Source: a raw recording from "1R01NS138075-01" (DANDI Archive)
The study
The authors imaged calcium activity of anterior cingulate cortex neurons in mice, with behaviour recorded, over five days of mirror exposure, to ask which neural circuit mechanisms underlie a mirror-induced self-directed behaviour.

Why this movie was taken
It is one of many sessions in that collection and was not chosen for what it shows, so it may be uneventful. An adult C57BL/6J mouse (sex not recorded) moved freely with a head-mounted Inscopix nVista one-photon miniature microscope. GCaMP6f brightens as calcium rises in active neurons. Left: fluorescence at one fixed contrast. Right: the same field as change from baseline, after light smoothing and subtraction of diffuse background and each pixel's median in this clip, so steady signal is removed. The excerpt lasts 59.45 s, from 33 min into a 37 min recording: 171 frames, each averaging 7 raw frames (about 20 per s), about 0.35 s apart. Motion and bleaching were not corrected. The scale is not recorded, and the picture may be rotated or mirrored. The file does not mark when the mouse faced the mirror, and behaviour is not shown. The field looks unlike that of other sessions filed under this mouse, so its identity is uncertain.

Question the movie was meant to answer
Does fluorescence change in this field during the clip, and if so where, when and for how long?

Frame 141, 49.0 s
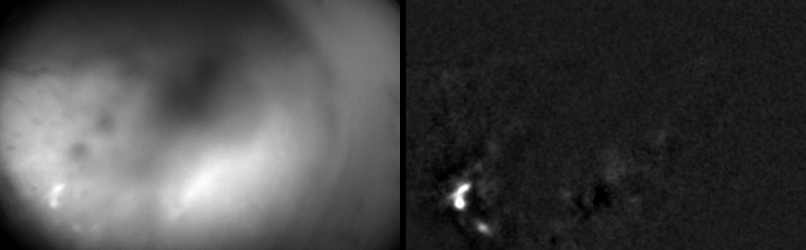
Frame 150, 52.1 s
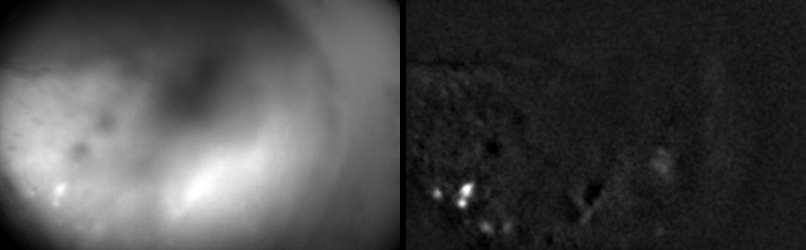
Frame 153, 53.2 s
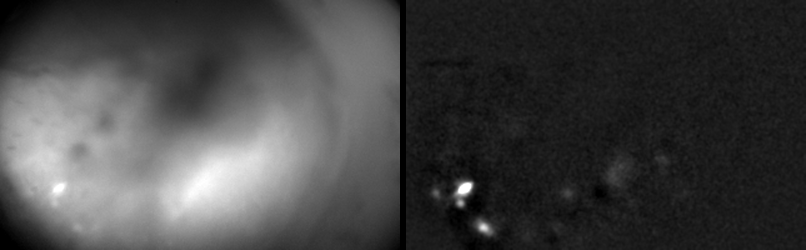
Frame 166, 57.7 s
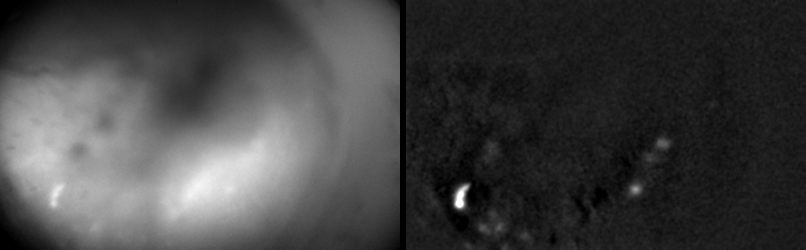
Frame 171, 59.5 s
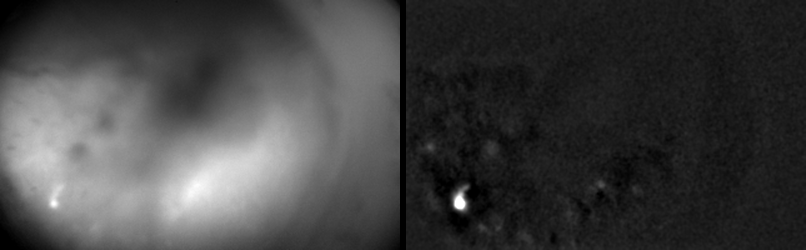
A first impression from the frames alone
Three touching sources switch between firing together and firing in alternation within ten seconds. Seen: soma and arm light together at 49-50 s; by 52-54 s the oval body is dazzling while the soma fades and a gap separates them; at 56 s the gap fills and the soma surges as the oval body's site declines; by 59.5 s the soma dominates and the arm is a stub. Each site was bright alone earlier (soma 13 s, middle 34 s, oval in the opening seconds). Inference: three adjacent neurons with partly shared drive change partners quickly. The alternation could reflect local competition through inhibition, different tuning to successive actions, or chance. Part of the arm could still be a dendrite.

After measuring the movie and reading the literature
Three touching spots flash together and separately
Three touching bright spots in one mouse's frontal cortex brightened together once and then re-brightened in different combinations over ten seconds, but a sequence like this appears about as often as chance predicts, and the dimming between flashes gives no clear sign that one spot silences another.

First, what could not be tested or came out against the idea. No behaviour, structural image or full-length recording was available, so tuning, cell identity and connections are untested. The joint-then-separate pattern is not above chance in any of six movies (p 0.12-0.53). One measurement speaks against a purely passive account: the oval body's last fading, while the round soma surged, was faster (0.77 s) than its own usual decay (1.97-2.25 s), though on five dim frames.

What is seen is as the first reader described, with one correction. The lower-left group is more than one source. Held-out fits rise from about 0.71 with one time course to about 0.92 with three, while a simulated single moving source gains nothing. The soma brightens alone at 13 and 46 s and the middle body alone at 34 s, leaving the others near zero. At the clip's start the oval was accompanied by the middle body. The late sequence is soma (45.8 s), all three (48.3-48.6 s), oval (51.8 s), soma and middle (about 56 s), soma (58.4 s). Thus 1 of 5 soma onsets is shared by all three, 1 mainly with the middle, and 3 are solo.

The simplest account is three neighbouring cells with separate activity, seen through an indicator that fades over about two seconds. Soma and middle fade no faster than usual while the oval fires, although its stray light could mask a faster fall. Across six movies decay is similar with or without a firing neighbour (1.66 and 1.73 s; one-sided p 0.06), and an injected 10% shortening would usually have been detected. A small effect, or inhibition of a silent cell, would be missed.

Shared local drive remains possible. Neighbours start together more than a shuffle predicts in four of five other movies, weakly here, but stray light contributes. For this trio the evidence shifts with the definition of an onset: p is 0.005, 0.062 or 0.17.

Averaging seven raw frames means 'together' is within about 0.7 s, and one-photon projection can make cells at different depths appear to touch. Neither would create the solo events. A neuron with independently active dendrites is not excluded.

The nearest paper I opened, PMC5871355, presents three close prefrontal neurons with separate traces; proximal co-activity is known in striatum (PMC12844889). The record does not mention this cluster. I judge it ordinary. Demixing the full 37 minutes and two-photon structure would decide what remains.

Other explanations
1. Shared local drive: about 30%, compatible with the best explanation. For: near joint onsets exceed a population-preserving shuffle in 4 of 5 other movies (p<=0.004); against: not in other2 (335 vs 340) and weak here (46 vs 37, p 0.084). Smoothed event trains: soma-middle 0.49 exceeds every shift, middle-oval p 0.026, soma-oval p 0.11; but discrete soma-middle onsets give p 0.12-0.15. Bleed-through and split cells also raise near counts.
2. One neuron with independently active dendrite: about 8% for part or all of the group; a thin process adding to the arm about 15%. Different time courses reject one shared signal, not independent dendritic events. A five-component fit shows a faint arm with the soma and a streak leaves the oval. Needs structural imaging; cannot be run.
3. Local inhibition or competition: about 7%. For: burst oval-soma fluorescence correlation -0.51; oval tail 0.77 s. Against: burst event correlation -0.25, p 0.23. Across movies decay is 1.66 s with a firing neighbour (n=154) and 1.73 s without (n=514): difference CI -0.21 to +0.08 s, one-sided p 0.06; an injected 10% shortening is detected in 90% of runs and 5% in 44%. So a large general effect is excluded, a small one is not. 100 of the 154 come from other2 and only 2 from this clip. Calcium cannot show inhibition of an already silent cell.
4. Motion, focus or display: about 2%.
5. Tuning to actions: cannot be tested; no behaviour supplied.

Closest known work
PMC5871355 (opened, passages only) is nearest: its Fig. 7G caption describes three example neurons close to each other in mouse prefrontal cortex under a one-photon microendoscope, with separated traces and crosstalk under another method. Same: adjacent, overlapping prefrontal sources needing demixing. Differs: GCaMP6s, other data, no analysis of changing partners. I read the caption, not the figure. Left as new: only this particular trio and its sequence.
PMC12844889 (opened, passages only): in striatum, co-activity is higher among proximal cells. Same: near-neighbour co-activity. Differs: region, 50-um or larger bins, no touching cells.
PMC10942583 (opened, passages only): GCaMP6f miniscope recording of ACC with CNMF-E in social behaviour; passages read do not address neighbours.
PMC9117354 (opened, passages only): comment on topographic coding in medial prefrontal cortex; no neighbour data in what I read.
PMC5911487 (search result only): single-cell stimulation in V1, a lead.
PMC3794294 (opened, search words not matched): nothing usable read.

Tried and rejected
One shared time course: rejected. Motion or brightness artefact: rejected. Switching more often than chance: not found, 0 of 6 movies. General faster decay beside a firing neighbour: not found, with injected effects as positive control. Field-wide burst at 48 s: frames 139-142 are not among the six frames with most onsets. Triple counting across movies (84, 45, 22, 69, 96): dropped, since it mixes in split cells and missed this trio. Five-component fit splits the soma and was not read as an extra cell. My earlier statement that no cell dims faster when a neighbour fires is withdrawn because of the oval's tail.
Processing: 7-frame averaging (0.35 s) hides order and spikes within a frame, so 'together' means within 1-2 frames (0.7 s). Projection of depth in one-photon light could make separated cells look touching and mixes their light. The excerpt cuts off the start of the first event and the end of the last. The right panel's median subtraction and narrow contrast exaggerate gaps and saturation; I measured the left panel. None of these would create separate solo events.

